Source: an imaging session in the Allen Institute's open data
# A resting visual cortex that bursts and still sees

This mouse spent an hour in front of a screen and ran for less than a minute of it. Its pupil, however, was never still. About five times a minute it widened abruptly and then slowly shrank. When there was little to see, the excitatory neurons of primary visual cortex followed that cycle, and most of those that followed it were more active when the animal was less aroused. As the pupil narrowed they began to fire together in half-second bursts. When it widened their activity fell.

Two things make these bursts interesting. They did little harm to the visual message: the direction of a moving pattern could be read from the cells as well on trials with a burst as on trials without one. And they were roughly half as strong in the deepest cells, near the layer that receives input from the thalamus, although those cells responded to most visual stimuli about as often. This small block of cortex seems to carry an internal signal and a visual one side by side, with different weights at different depths.

## The tissue and the experiment

Signals from the eye pass through the thalamus and enter primary visual cortex mainly in layer 4. Layer 4 drives layer 2/3 above it, where pyramidal cells excite one another, recruit inhibitory neurons and send the result to other cortical areas. Both layers also receive acetylcholine and noradrenaline from systems that set the animal's level of arousal. Under steady light, pupil size is a useful outward sign of those systems.

The recording comes from the Allen Institute's V1 Deep Dive project. The animal was a 21-week-old male whose excitatory neurons made the calcium indicator GCaMP6s, which brightens when a cell fires. A two-photon microscope visited six planes, from 242 to 322 µm deep, six times a second. That span probably covers the bottom of layer 2/3 and the top of layer 4, though no anatomical marker confirms it. Many neurons showed up in more than one plane, so 2,634 outlines reduce to about 1,650 cells. Activity is given as a percentage change in a cell's fluorescence, after removing the glow of the neuropil, the mesh of axons and dendrites around it.

The head-fixed mouse had no task. It saw drifting stripes (gratings) that either filled the screen or sat in a small window, sparse flashing squares, photographs, a repeated film and five minutes of plain grey.

The basic responses were ordinary. The film drove 69% of cells repeatably. Full-screen gratings drew tuned responses from 33% and small gratings from 32%, with coarser stripes usually preferred. The flashing squares revealed a receptive field, the patch of visual space that a cell watches, in 30%. Light and dark squares won about equally often, and the fields formed an orderly map some 22° by 11° across. Strongly driven cells reached half their peak grating response in a median of 0.7 to 0.8 s, a time that includes the indicator's slowness.

## Cells burst together when the pupil is small

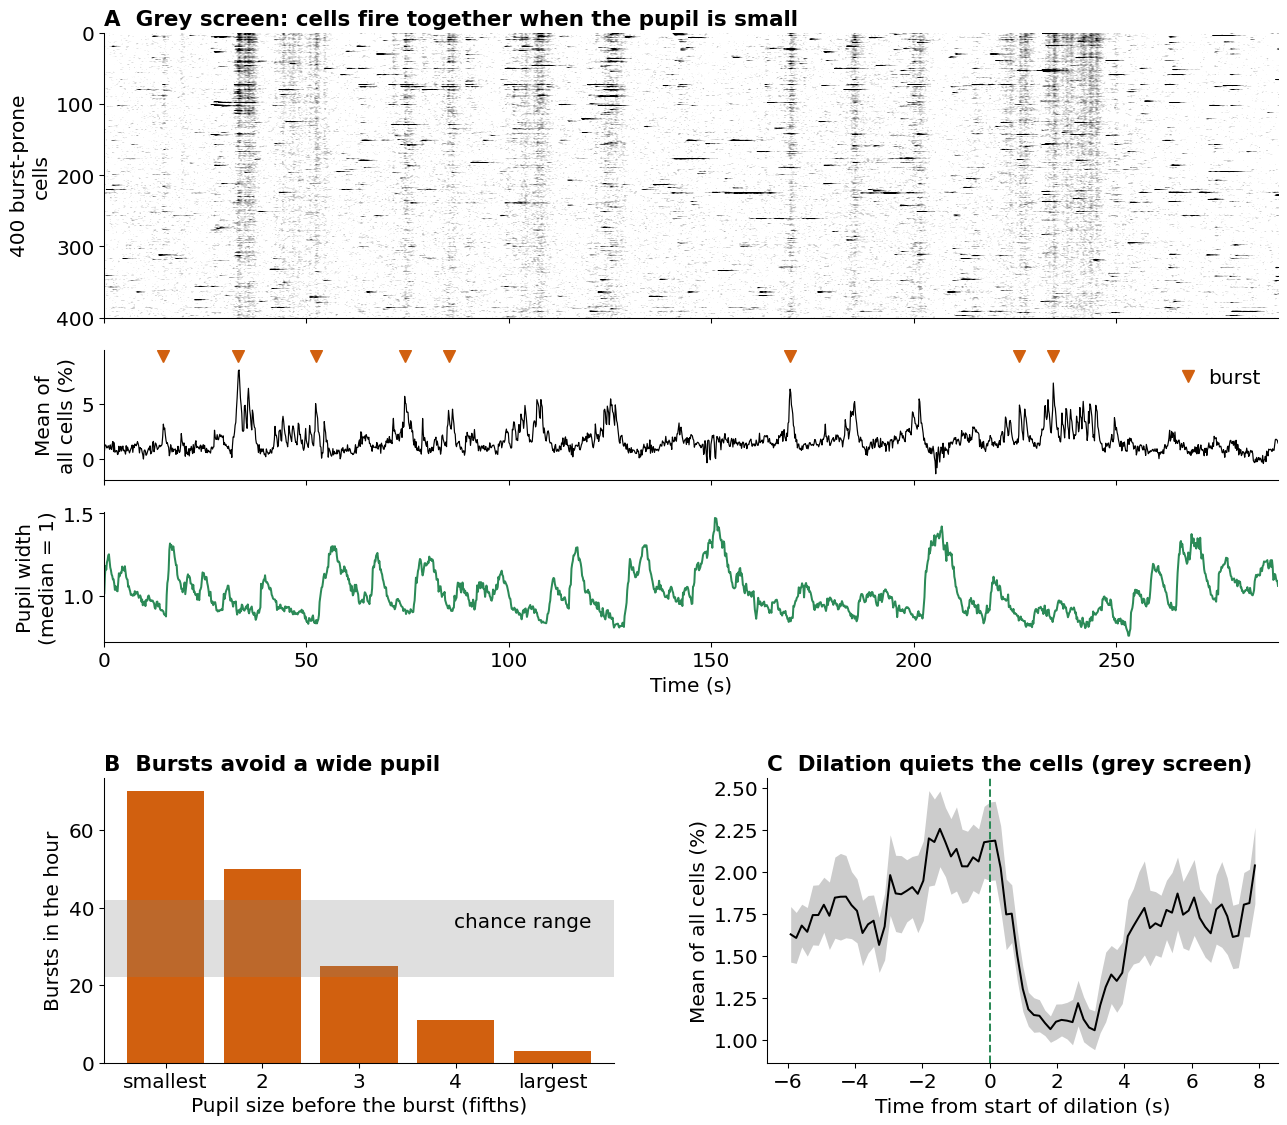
The tissue produced 159 bursts, or 2.7 a minute, counting each time the neuropil of the whole volume brightened by more than 20% within a second. A typical burst lasted 0.5 s at half height. Bursts came in flurries, with 41% of the gaps shorter than five seconds, twice the share expected of independent events. They were the large end of a continuous range of fluctuations, so smaller ones are also visible in panel A.

A burst was broad but thin. Across many bursts, 43% of cells showed a dependable rise, a share that doubles if less of the neuropil glow is removed. In any one burst only about 5% made a jump that stood clear of the noise, against 2% at random moments, and the most was 16%.

The pupil predicted when bursts would come (panel B). Within each stimulus block, the fifth of the time with the smallest pupil held 70 bursts and the fifth with the largest held 3. Chance would give about 32 each. Events defined by the cell bodies alone showed the same slope, 60 against 8. Running and eye movements are poor explanations: one burst fell during running, and only 3% fell within a second of a rapid eye movement.

Bursts needed no stimulus, occurring 1.6 times a minute on the grey screen, but they exceeded four a minute during flashed squares and photographs. Time in the session also mattered. The same full-screen gratings were accompanied by 4 bursts at the start and 32 about three quarters of an hour later, when the pupil was somewhat smaller.

Other work has shown that slow, synchronous cortical activity grows as the pupil constricts and is suppressed as it dilates (Reimer and colleagues, 2016). These bursts are probably that activity, seen cell by cell. A rival reading deserves mention, because some GCaMP mouse lines produce epilepsy-like discharges, occasionally including mice with the indicator gene used here (Steinmetz and colleagues, 2017). In visual cortex such discharges can be infrequent and may show mainly in the neuropil, as these bursts did. But they form a distinct class of stereotyped events, whereas the bursts here were graded in size. That favours a normal drowsy state, but only an electrical recording could settle it.

## Arousal quiets many more cells than it excites

On the grey screen, 42% of cells were less active when the pupil was wide, and only 3.6% were more active. Chance would put 1% in each group. The pupil accounted for only about 4% of a single cell's fluctuations on average, but the mean activity of all cells correlated with pupil width at −0.55, and just as strongly with the large bursts left out. Cells spent 2.5% of the time in clear calcium transients when the pupil was in its smallest quarter, and 1.6% when it was in its largest. They also became more independent, with the average correlation between two cells falling from 0.022 to 0.006.

These leanings belonged to the cells. Of 697 cells that arousal quieted on the grey screen, 641 leaned the same way during the flashing squares. So did 51 of the 59 that it excited.

The switch was quick (panel C above). Population activity stood at 2.1% in the last two seconds before a dilation and fell to 1.1% within roughly a second of its start. It fell in 27 of the 31 dilations on the grey screen. The effect faded when there was more to see: the drop was small during flashing squares, unreliable during gratings and absent during photographs and the film.

Across all 304 dilations, bursts crowded around the moment of onset. They occurred at 7.6 a minute from one second before to half a second after, against about 3 by chance, and at 1.8 a minute over the next 2.5 s. It is tempting to think that a burst rouses the animal, but the evidence is weak. A dilation followed 41% of bursts and 29% of burst-free moments with a similar pupil history, yet one to three seconds later the pupil was on average no wider after a burst. Bursts may simply mark the bottom of the cycle.

Noradrenergic and cholinergic axons in cortex are known to become active about half a second to one second before the pupil widens (Reimer and colleagues, 2016). Their arrival probably ends the synchronous state, and the slow indicator and slow iris then report the change at about the same time. Neither transmitter was measured here.

## The same cells tend to join the bursts

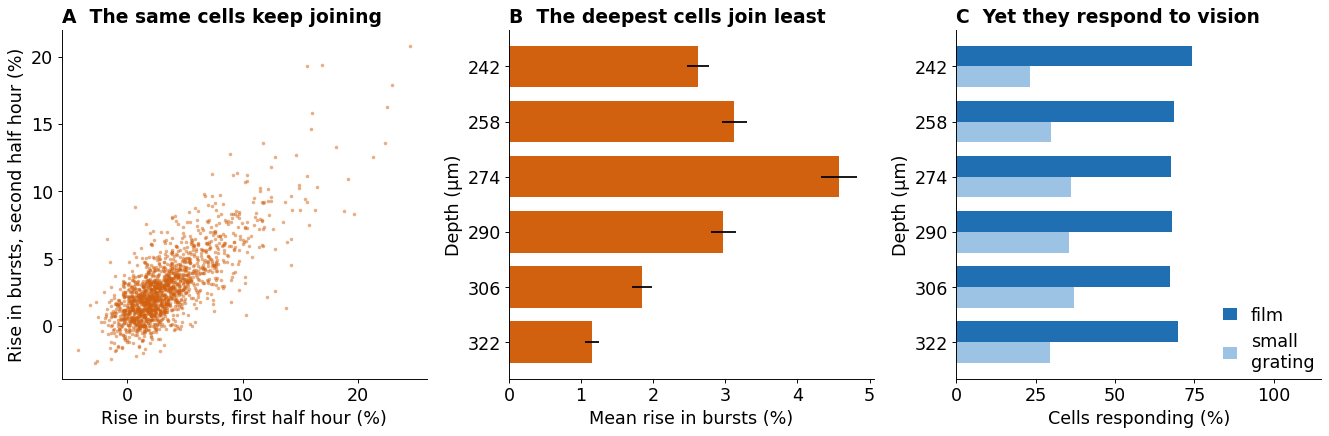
Cells kept their roles through the hour (panel A). A cell's average rise in the bursts of the first half hour predicted its rise in the second with a correlation of 0.77. This remained 0.67 after allowing for depth, brightness and signal quality, and about 0.5 for lasting calcium transients alone, which leftover neuropil glow cannot easily mimic. The keenest tenth of cells, picked in the first half, joined 14% of the later bursts. The least keen half joined 2%, about the chance level.

This is a lasting bias rather than a fixed team. Any two bursts shared little of their pattern, with a median correlation of 0.04, although measurement noise lowers that figure. Nor did cells within a plane keep a repeatable order of early and late joiners. A sequence lasting only tens of milliseconds would have been invisible.

The cells that burst most were those that arousal quieted most. Burst strength during visual stimulation correlated at −0.52 with a cell's relation to the pupil on the grey screen. It said almost nothing about how faithfully the cell followed the film (−0.08). Burst cells were not blind, either: 62% of the keenest tenth were tuned to gratings, against 48% of all cells.

Cortical neurons are known to range from "choristers", which follow the local population, to "soloists", which ignore it, and choristers receive more local synaptic input (Okun and colleagues, 2015). The likely mechanism here is the same. Cells with many local excitatory inputs would be swept up whenever the network surges, and would lose the most drive when arousal stops the surges.

## The deepest cells stand partly outside the bursts

During bursts, cells at 306 and 322 µm rose only 43% as much as the cells above them (panel B above), or between a quarter and two thirds as much, depending on how the neuropil glow is removed. They rose less in 90% of individual bursts. The average rise was 2.6% in the top plane, peaked at 4.6% at 274 µm and fell to 1.2% in the bottom plane. Arousal also had less hold on the deep cells, quieting 28% of them against 49% higher up.

Deeper tissue is harder to image, but that seems insufficient to explain the gap. The film drove 69% of the deep cells and 70% of the upper ones, and small gratings drove 33% and 31% (panel C), although full-screen gratings drove fewer deep cells, 27% against 36%. The deep cells' best grating responses were 79 to 90% as large as those above. Among cells of similar signal quality, deep cells still showed only 42 to 55% of the burst signal. Optics probably does shape the profile in part. The peak lies in the plane with the cleanest signals, some signal seems to leak between planes, and the deep neuropil responded about a fifth less to gratings and bursts alike.

A reasonable guess is that the recording crosses into layer 4 near 300 µm. Cells there would be governed more by the thalamus, and cells above more by the recurrent network that amplifies bursts. One volume in one mouse cannot establish a laminar rule, but the change over so short a distance is worth seeking elsewhere.

## The visual message survives the bursts

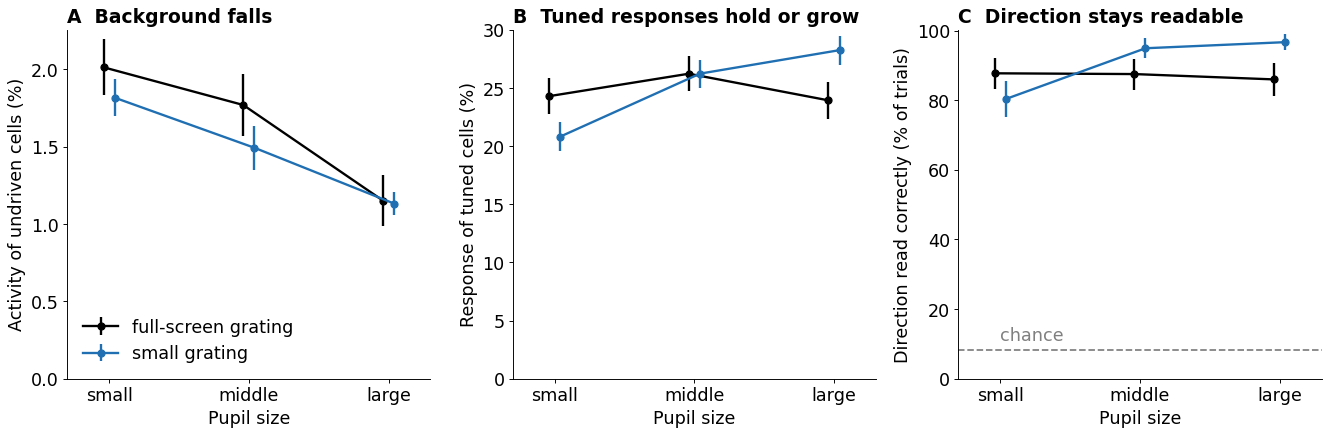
During gratings, arousal acted most consistently on the cells that the stimulus was not driving. Their activity fell from 1.9% in the third of trials with the smallest pupil to 1.1% in the third with the largest, and it did so for both grating sizes (panel A). Cells tuned to the grating on the screen responded at around 25%, more than ten times that background.

A burst raised the background from 1.3% to 3.5% and left the tuned response almost unchanged, at 26% against 25%. The population therefore still showed which of twelve directions was on the screen. With the mouse at rest, direction could be read correctly from 33 of 36 single trials containing a burst (92%), most of them full-screen, and from 89% of the 314 without one. Chance is 8%. The probable reason is that a burst spreads a little activity over cells of many preferences, while a grating puts a great deal into a few dozen. Each trial lasted two seconds, four times as long as a burst, so faster or finer discriminations might suffer more.

Low arousal was not entirely free of cost. Responses to full-screen gratings were 24% with either a small or a large pupil, but responses to the small grating grew from 21% to 28% (panel B). Correct readings of its direction rose from 80% to 97% (panel C). Most of that growth in response came from the later of the two blocks. A small stimulus may depend more on cortical amplification. It is also more easily displaced by a drifting eye or hidden by a drooping lid, and this session does not separate those causes.

Running was another matter. In the 18 grating trials with running, tuned responses averaged 45%, in line with the known boost from locomotion. All came in the first ten minutes, so running and novelty are confounded.

## Small and large gratings recruit different cells

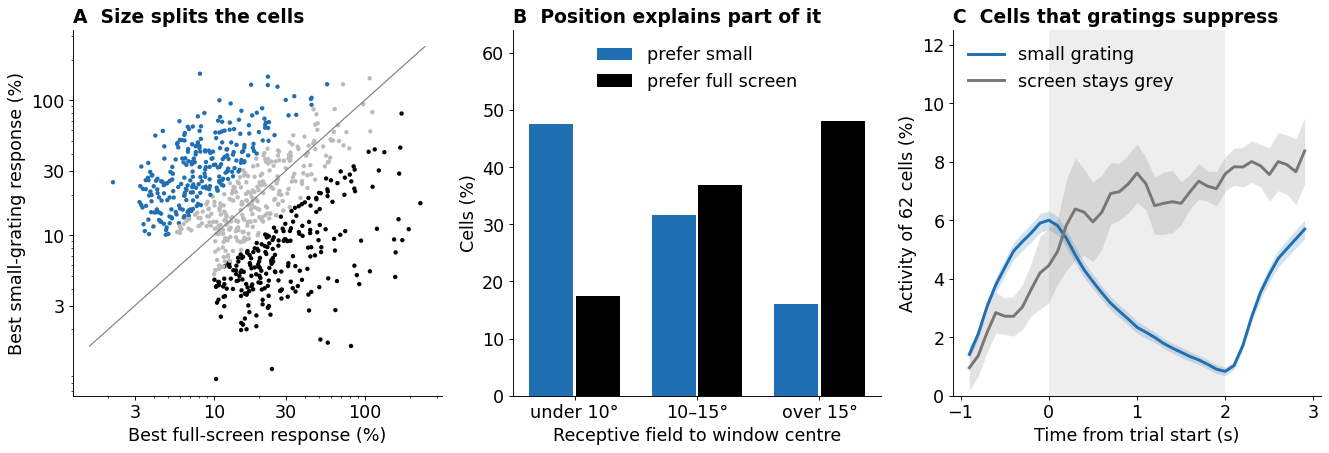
Neurons in visual cortex usually respond less when a pattern extends beyond their receptive field, an effect called surround suppression that is strongest in stationary mice (Ayaz and colleagues, 2013). One might therefore expect the full screen to drive this population much less than the window did. It did not. Among the 791 cells tuned to either size, the best response averaged 24% for both.

That equality hid a large exchange of cells along a continuous range of preferences (panel A). Some 34% responded at least twice as strongly to the small grating, and 30% at least twice as strongly to the full screen. Size preference was repeatable between blocks more than half an hour apart, with a correlation of 0.69. Two blocks of the same size shared about 40% of their tuned cells, whereas blocks of different sizes shared about 19%, even when shown back to back. Cells that answered to both sizes kept broadly similar tuning.

Position appears to explain part of the exchange (panel B), although the vertical alignment of receptive fields and window had to be inferred from the responses themselves. Among cells with receptive fields within 10° of the window's estimated centre, 48% preferred the small grating and 17% the full screen. Beyond 15° the shares reversed, to 16% and 48%. The full screen thus seems to suppress cells that the window served well while reaching others that the window missed. Somatostatin-expressing inhibitory neurons, which pool activity over a wide area, are a known source of such suppression (Adesnik and colleagues, 2012) and the likely one here.

The two stimuli also differed for the eye. It drifted along with the full-screen stripes on 87% of trials, about six times as far as with the small ones, as expected of the reflex that steadies a moving scene. The drift was under 1% of the eye's width per trial, probably too little to explain the exchange.

## A few cells are most active when the stripes are gone

Small gratings reliably suppressed 62 cells, or 3.8% (panel C above). Their activity fell from 6.0% at the start of a grating to 0.8% at its end, and began to recover within about 0.2 s of its disappearance. This was more than a fading response to the end of the previous grating. On the eight trials when the screen stayed grey, their activity stayed high. In the long grey period they were two to three times as active as the average cell.

Of 39 such cells picked from the early block alone, 35 fell again in the late block. Only 3% of the 62 had a tuned excitatory response to the small grating, yet 85% followed the film repeatably, so they are visual cells. The count is soft: a more cautious removal of neuropil glow leaves 17.

Full-screen gratings held this group down too. The cells recovered less in the one-second gap after a full screen, however, so they had less far to fall, and only 18 cells in the volume showed a reliable drop within a trial. Measured against the long grey period, the two sizes did much the same thing: the small grating suppressed 27 cells, the full screen 23, and 21 cells were in both groups.

The retina contains ganglion cells that fire in uniform light and are silenced by contrast, and these cortical cells might inherit that signal. They might instead be spontaneously active neurons inhibited by their stimulus-driven neighbours. This session cannot tell the two apart.

## What this session adds

In this one mouse, the activity that cells shared near the probable border of layers 2/3 and 4 reflected the animal's state, most clearly when there was little to see. It grew as arousal fell, favoured the same cells through the hour and was weakest in the deepest planes. Vision used the same tissue differently, driving a few cells hard and changing which ones with the size of the stimulus. More activity here did not mean more seeing: in the resting mouse, background activity was highest when the pupil was smallest, while the identity of the strongly driven cells went on reporting what was on the screen.

